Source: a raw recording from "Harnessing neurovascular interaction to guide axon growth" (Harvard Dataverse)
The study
The authors grow microvessels from human brain endothelial cells (hCMEC/D3, unlabelled) and GFP-labelled human brain vascular pericytes in a collagen/hyaluronan hydrogel inside a microfluidic device, and test their barrier function. No neurons or axons are described in this assay.

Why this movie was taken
It is one of several stage positions imaged in the barrier assay; fields from one device may overlap, and not every field need contain a lumen. The file name indicates culture without flow (static) and names no thrombin; other recordings add 10 U/mL thrombin. During imaging, 4-kDa FITC-dextran is perfused through the gel, outside the vessels, at 1 µL/min; the onset of perfusion is unrecorded. Culture day 5, per the paper. Single confocal plane, one grey channel (488 nm) showing both pericyte GFP and dextran; places without dye look darker than dye-filled gel. 61 frames, 60 s apart, 0 to 60 min. Originally 0.82 µm/pixel at 1024 px, smoothed and shrunk to 768 px; fixed contrast, gamma 0.7. Not registered, so gel or focus drift can move cells or take them out of plane. An abrupt view change at frame 57 is an imaging artefact (inferred sample or focus shift).

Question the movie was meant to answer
How does dextran fluorescence change over time in the gel and inside any vessel lumens in this field?

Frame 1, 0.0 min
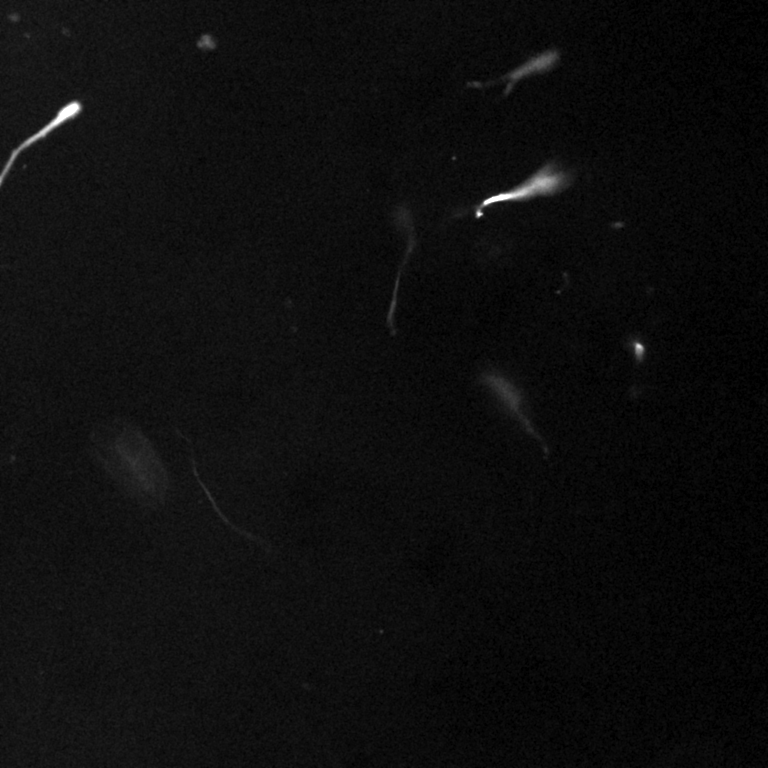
Human brain pericytes and endothelial cells share a collagen/hyaluronan gel here, a pared-down model of the brain microvessel wall. In such vessels, endothelial cells line the lumen and seal their borders with tight junctions, while pericytes attach from outside and help stabilise the barrier. The test runs from tissue side to blood side: 4-kDa FITC-dextran, small enough to move readily through the gel's water-filled mesh, is supplied outside the vessels. A sealed lumen should stay darker than the filling gel, and a leaky one should catch up.

At this point the gel holds little detectable dextran. It is nearly black, with perhaps a slightly higher signal on the left, which could be the first dye arriving or just uneven illumination. The GFP therefore stands out: scattered pericytes have a club-shaped body drawn into one or two thin processes, a shape typical of cells gripping and exploring a 3D fibrous matrix. Blurred cells probably lie partly out of the plane, and the small bright spots may be cell fragments or processes crossing it. The pericytes point in different directions and do not outline a common tube. No lumen can be identified, but the unlabelled endothelium would be invisible until dextran surrounds it, so a vessel cannot yet be ruled out.

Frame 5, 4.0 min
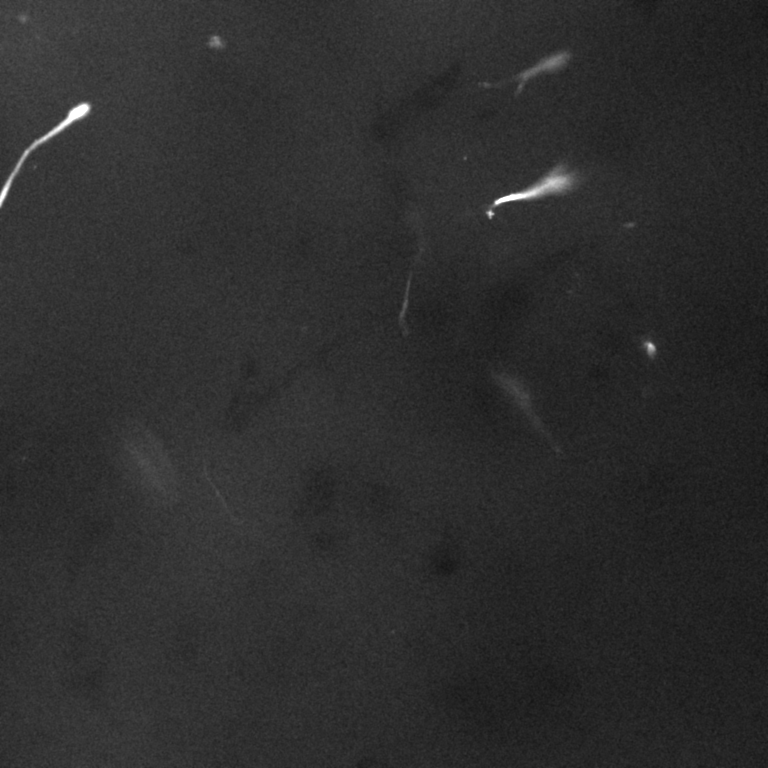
Dextran is now filling the gel's pore space. The extracellular signal barely rises over the first two minutes, then climbs faster through 4 min and stays stronger on the left. That supports the earlier hint of dye entering from that side, although uneven illumination could add to the gradient. Because the rise spans the whole field within minutes, perfusion-driven flow probably helps diffusion carry the dye.

The filling dye reveals unlabelled structures that exclude it: an elongated dark band beside the uppermost pericyte, a fainter oblique streak near the centre, and several rounded patches below. These are probably endothelial cells or cords, since intact membranes exclude dextran, but sealed lumens cut by the plane would also look dark. None yet shows a clear wall around a continuous tube, so barrier function cannot be judged.

The pericytes keep their shapes and shift together, which indicates gel drift rather than migration. Some processes fade, probably through focus change and lost contrast rather than retraction.

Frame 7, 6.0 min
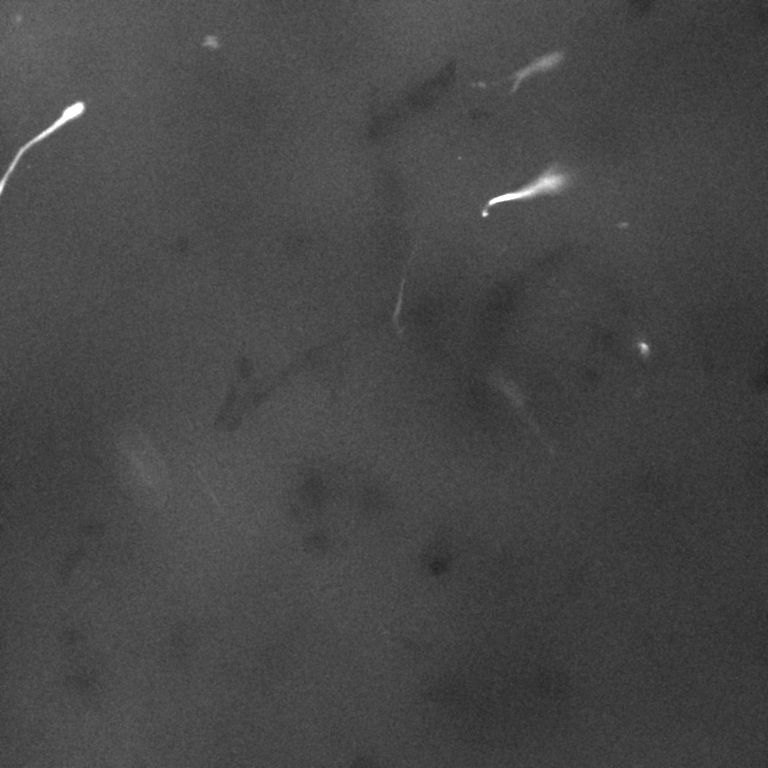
Dextran is loading the gel's pore space at its fastest here and already begins to slow: extracellular signal rises in both minutes, but the second adds clearly less than the first. The right side is brightening too, though it still lags the left, so the dye front has probably passed and concentrations are building up across the field.

Cells that exclude the dye now stand out better. The oblique streak near the centre resolves into a forked body with a long, thin arm, and the band beside the uppermost pericyte has clearer, tapered ends. These shapes fit spread endothelial cells or a thin cord better than an open tube, although unlabelled or weakly GFP-expressing pericytes could look similar. Their interiors brighten less than the gel; some of that rise is probably out-of-focus dye, so it is not evidence of leakage. No walled lumen is visible.

The pericytes keep their shapes and shift together by about 5 µm, as a drifting gel would carry them. The faintest processes are losing contrast against the dye, with no clear sign of retraction.

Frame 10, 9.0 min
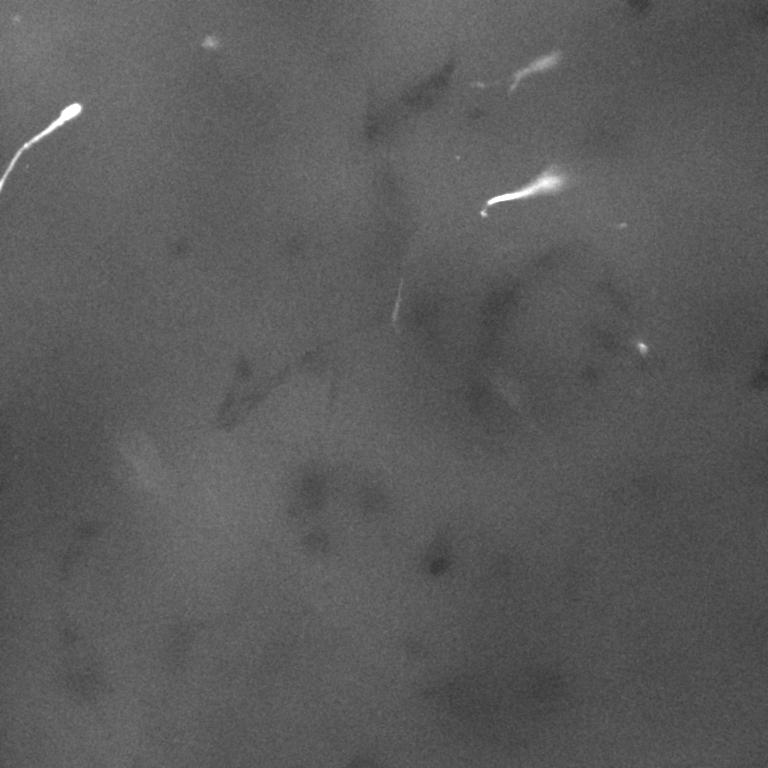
Dextran is still accumulating in the gel's pore space, and the right side keeps brightening while remaining dimmer than the left. Perfusion is therefore still supplying dye, with no plateau yet.

The stronger background brings out more unlabelled, dye-excluding cells. Below the brightest central pericyte, a broken arc of dark cells and patches partly encloses an area roughly 150 µm wide. Its interior brightens along with the surrounding gel, so this is not a dye-free, sealed lumen. It could be cells loosely arranged around gel, or an open or leaky vessel cut by the plane; the gaps make the first at least as likely. The forked cell and the band beside the uppermost pericyte also keep excluding dye, as intact cells should.

The dim pericyte at the arc's lower edge nearly disappears. Its weak GFP is probably being matched by dye around it, perhaps with some focus drift, so this need not mean retraction. The brighter pericytes keep their shapes.

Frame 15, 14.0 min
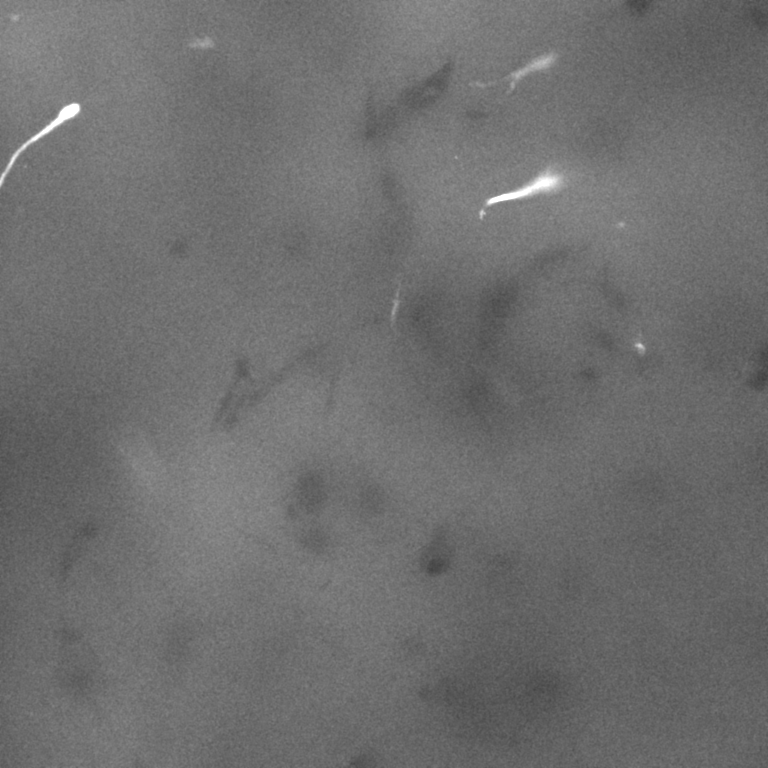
Dextran keeps accumulating in the gel's pore space, rising gradually across these five minutes. The right side is still filling and remains somewhat dimmer, so the gel has not reached a plateau and perfusion is probably still replacing dye-free fluid there.

Inside the broken arc of dark cells, signal rises along with the gel outside, and the arc's gaps stay open. With no lag to suggest a barrier, the space is more likely gel continuous with its surroundings, or an open or leaky vessel, than a sealed lumen. The arc's cells and the forked cell still exclude dextran, so their membranes appear intact. The band beside the uppermost pericyte shows a slightly paler patch between dark edges, perhaps dye-filled gel between cells or above them; it is too small to call a lumen.

The detached tip of the brightest pericyte loses about a quarter of its signal and changes outline while its body stays put, and the compact GFP-positive spot near the top spreads sideways into several lobes. The uppermost pericyte's process is unchanged. Slow focus drift through existing processes is likelier than outgrowth, though small local movements remain possible.

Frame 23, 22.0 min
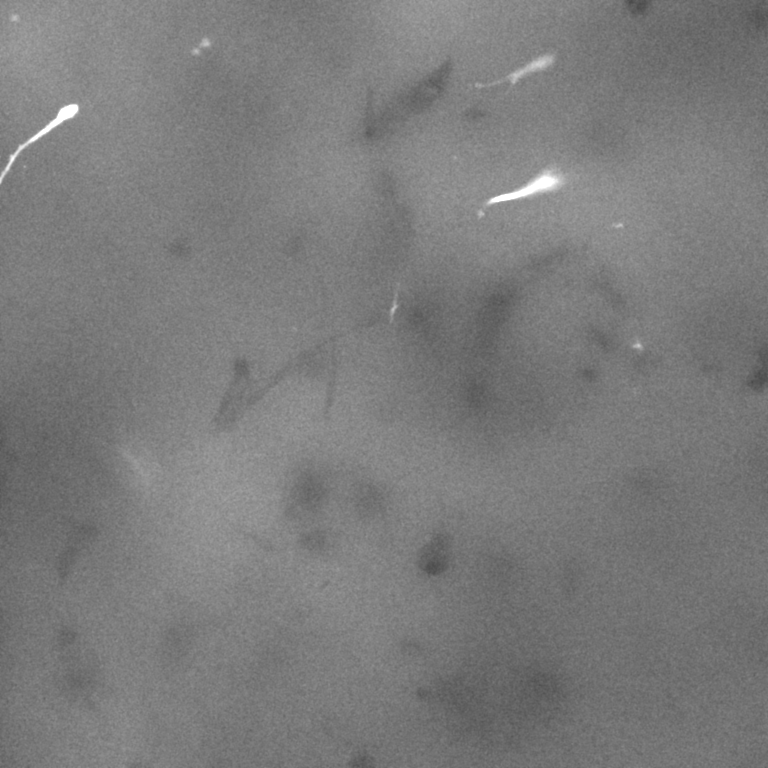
Dextran is still accumulating in the gel, but more slowly than during the early fill. Over these eight minutes the background rises by roughly a fifth and the right side brightens with the rest, so supply still exceeds loss and no plateau is reached.

The space inside the broken arc of cells continues to brighten with the gel outside, and the gaps persist. It therefore still shows no sign of a barrier, and an open or leaky vessel remains possible.

The forked cell's thin arm reaches close to the small central GFP-positive process and does not change over the interval; contact cannot be established in one plane. The thin curved process at lower left, which glowed with GFP at the start, now reads darker than the gel along much of its course. Dye outside has probably outshone its weak GFP, so some dye-excluding cells may be dim pericytes rather than endothelium.

The lobed GFP spot near the top separates into two, about 15 µm apart by the end. A branching process crossing a drifting plane could do this, as could a moving process or fragment. The brightest pericyte's detached tip keeps fading.

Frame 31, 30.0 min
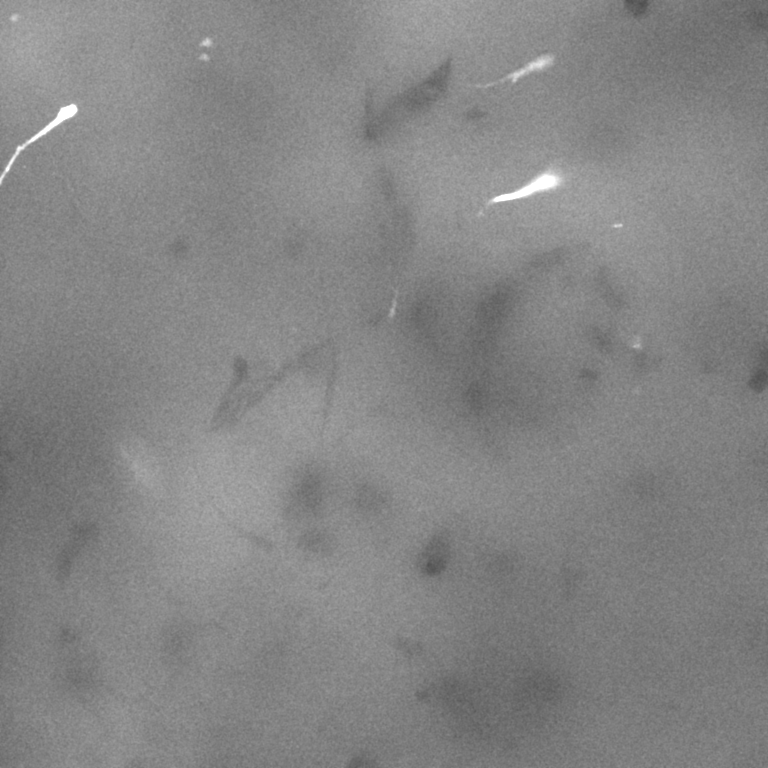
Dextran is still loading the gel: extracellular signal rises by about another tenth over these eight minutes, more slowly than during the early fill but with no plateau yet. The right side stays a little dimmer. Supply therefore still exceeds loss by diffusion and outflow. The space inside the broken arc brightens in step with nearby gel and its gaps persist, so it still shows no sign of a barrier.

Dye-excluding cells stay dark after half an hour, as expected of intact membranes. The forked cell's arm and the straight branch below it hold their contrast, with neither outgrowth nor retraction. The curved process at lower left becomes darker and more continuous, and the blurred GFP-positive streak near it sharpens, while the brightest pericyte's detached tip and the small central GFP process dim. Gains and losses in separate cells favour slow focus drift over coordinated remodelling.

One of the paired GFP spots near the top shifts about 10 µm relative to its neighbour, swinging round it with the gap almost unchanged at about 16 µm. This could be a slanted or curved process crossing a changing plane, or real local movement.

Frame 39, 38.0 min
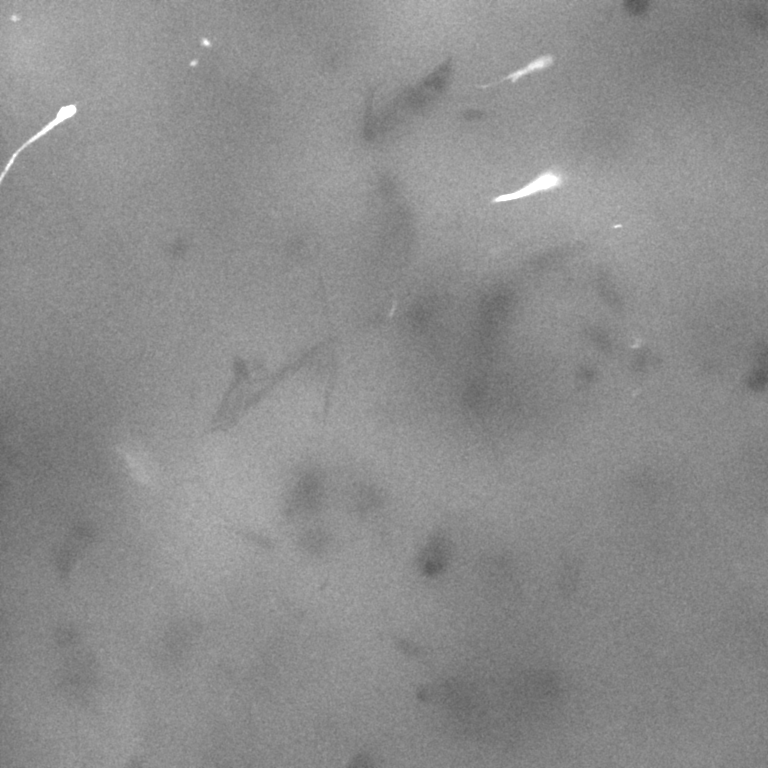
Dextran keeps building up in the gel: extracellular signal rises by nearly another tenth over these eight minutes, almost as much as in the eight before. The gel is therefore not yet at a plateau, and supply still outpaces loss. The right side remains slightly dimmer. The space inside the broken arc rises with nearby gel and its gaps remain, so it shows no retained barrier. Dye-excluding cells continue to exclude dye.

The lower of the paired GFP spots moves about another 13 µm, widening the gap to its stationary neighbour from about 16 to 26 µm. It reverses its earlier sideways drift, and a straight process crossing a steadily drifting plane should not turn back. A curved process crossing the plane, or a moving process or fragment, fits better. The brightest pericyte's detached tip fades out by about the middle of the interval and the small central GFP process dims further, while its body and the other pericytes stay in place. The forked cell's arm holds its contrast. Focus drift probably explains the fading, although small changes in process shape cannot be excluded.

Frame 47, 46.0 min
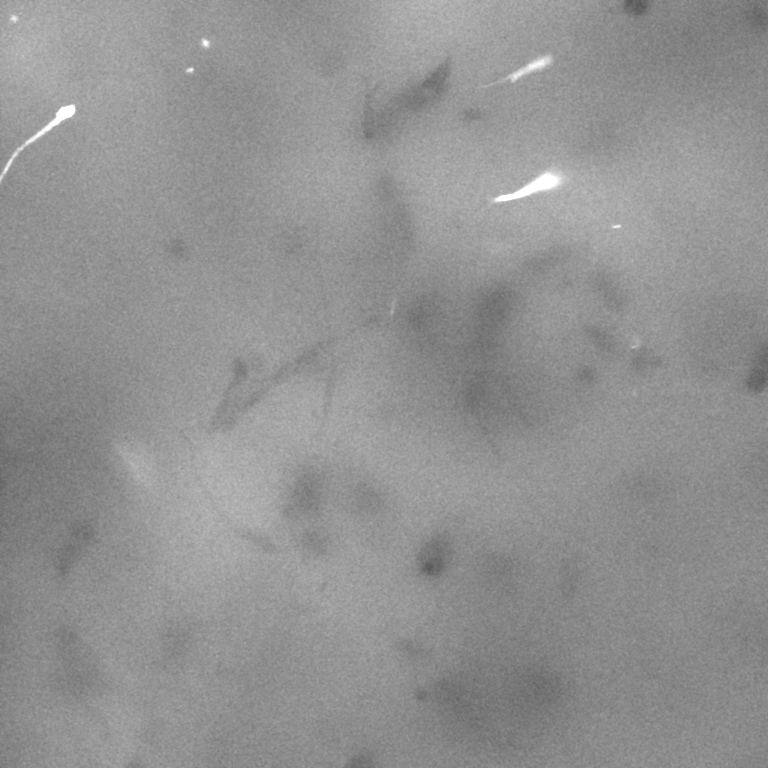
Dextran loading finally levels off in this interval: extracellular signal rises by about another twentieth, nearly all of it in the first six minutes, and then hardly changes. Either supply now balances diffusion and outflow, or the gel has equilibrated with the perfused solution. The space inside the broken arc follows the same course and its gaps stay open, so there is still no dye-excluding lumen to test here. Dye-excluding cells stay dark, as intact membranes should keep them.

The thin dye-excluding processes hold their shape and contrast: the forked cell's arm toward the small GFP-positive process, one below the arc, and the curved one at lower left. No outgrowth or retraction is detectable. The small central GFP process dims a little further, consistent with slow focus drift.

The lower of the paired GFP spots moves roughly another 8 µm, to about 34 µm from its nearly stationary neighbour, and now heads more directly away from it. A curved process crossing a drifting plane, or real movement of a process or fragment, remains possible.

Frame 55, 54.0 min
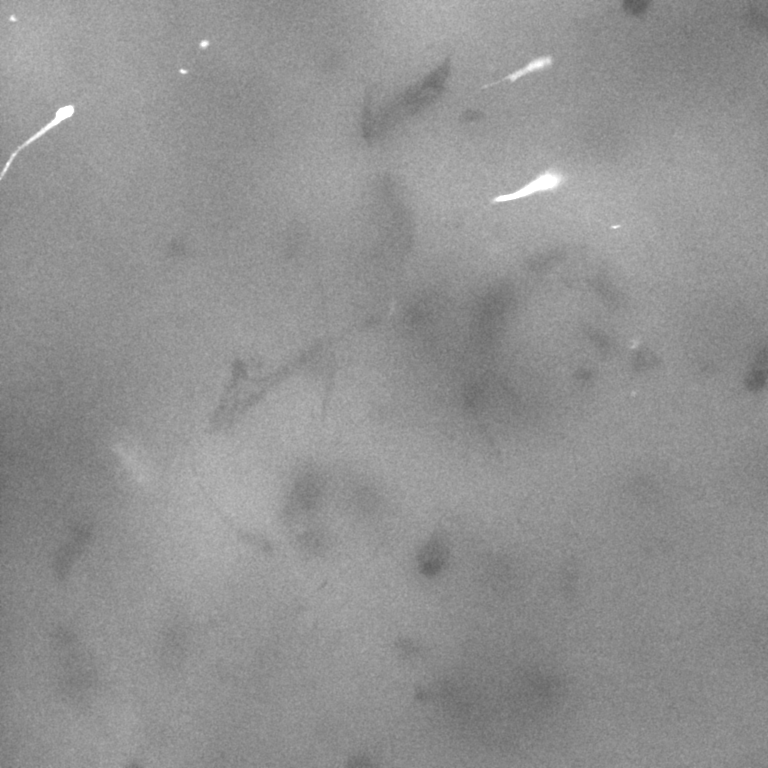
Dextran in the gel holds its plateau: extracellular signal barely changes over these eight minutes, so supply balances diffusion and outflow or the gel has equilibrated with the perfusate. The space inside the broken arc stays as bright as nearby gel, and the gaps between its cells remain. With no dye difference left, this late phase says little more about a barrier; the absence of a lag during filling is the stronger evidence against a sealed lumen here. Dye-excluding cells still exclude dye, as intact membranes should.

The thin process below the arc, the forked cell's arm and the cells at lower left keep their shape and contrast. The small central GFP process fades a little further, probably through slow focus drift. The lower of the paired GFP spots moves about another 6 µm, now mostly sideways, so the gap widens only to about 38 µm. This further turn argues against a straight slanted process, but a curved one or real movement is still possible. The main pericyte bodies stay in place, with no clear migration.

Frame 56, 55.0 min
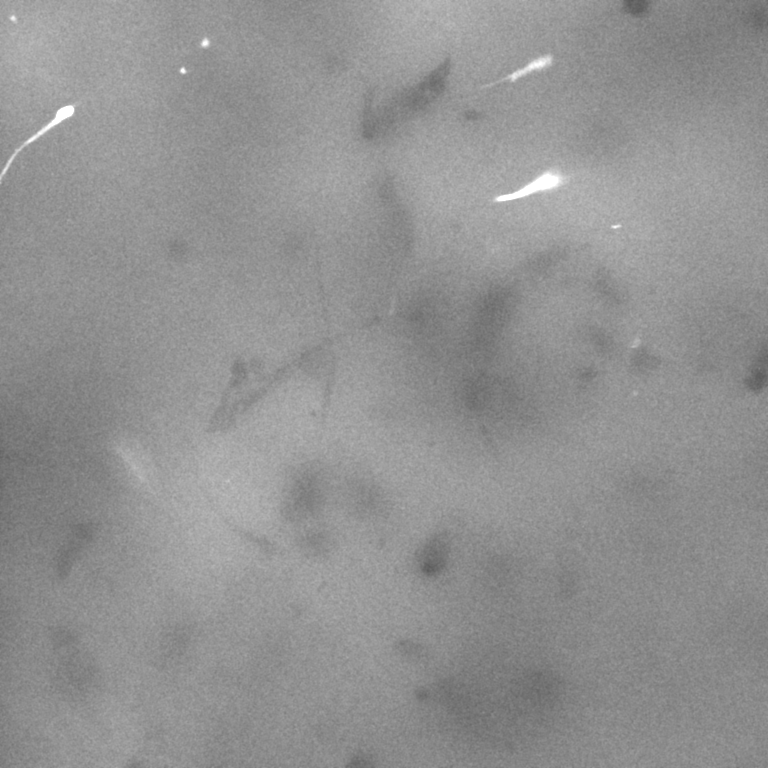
Dextran in the gel stays at its plateau over this minute, and the space inside the broken arc remains as bright as the gel around it, so the barrier reading is unchanged. The arc's gaps persist on its far side.

The cells do not change detectably either. The forked cell's long arm, the hair-thin process running up from it, the process below the arc and the curved process at lower left all keep their positions and contrast; small differences in how crisp they look are no larger than between other neighbouring minutes. The paired GFP spots keep nearly the same spacing, and the main pericyte bodies stay in place, with no sign of migration. A minute without change fits cells that remodel slowly in a dense 3D gel, already filled with dye.

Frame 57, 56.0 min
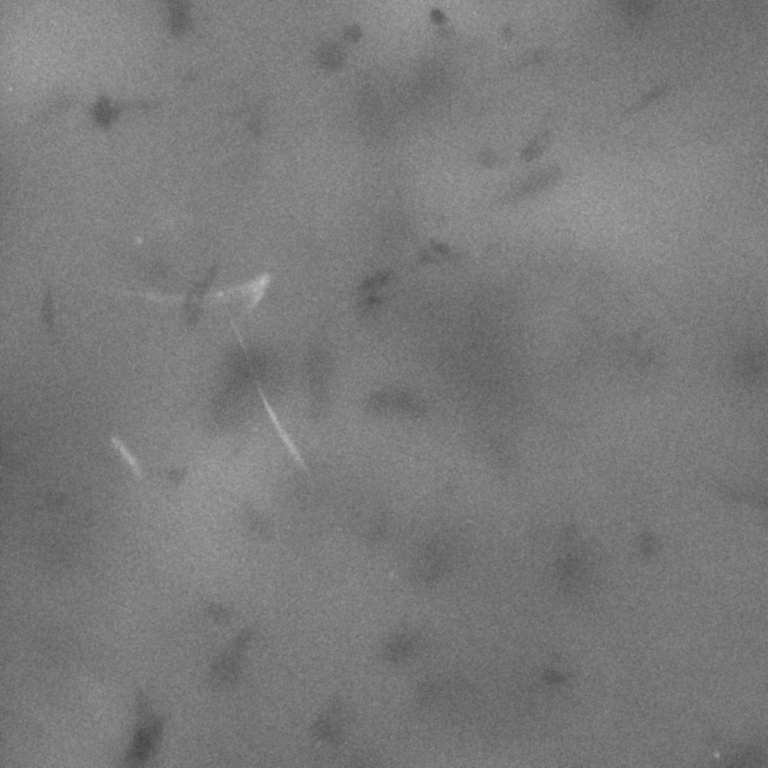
The jump within one minute moves the optical section to a different depth of the gel; the cells have not reorganised. Several dye-excluding cells persist as blurred shadows in nearly the same places, including the band near the top and the arc's left side. The blurred GFP-positive streak at lower left sharpens where it was, as expected if the plane moved toward that process. The bright pericytes have therefore most likely left the plane rather than died or migrated.

The new plane cuts other pericytes: one has a triangular, faintly fluorescent end with a long, thin process, and a straight process lies below it. Small unlabelled cells here also exclude dextran, so dye-filled gel with scattered cells extends through this depth, and no walled lumen is visible.

The gel looks dimmer, but a different depth can change collected signal, so this is not evidence of dextran washout. Intensities from here on should not be joined to the earlier filling curve.

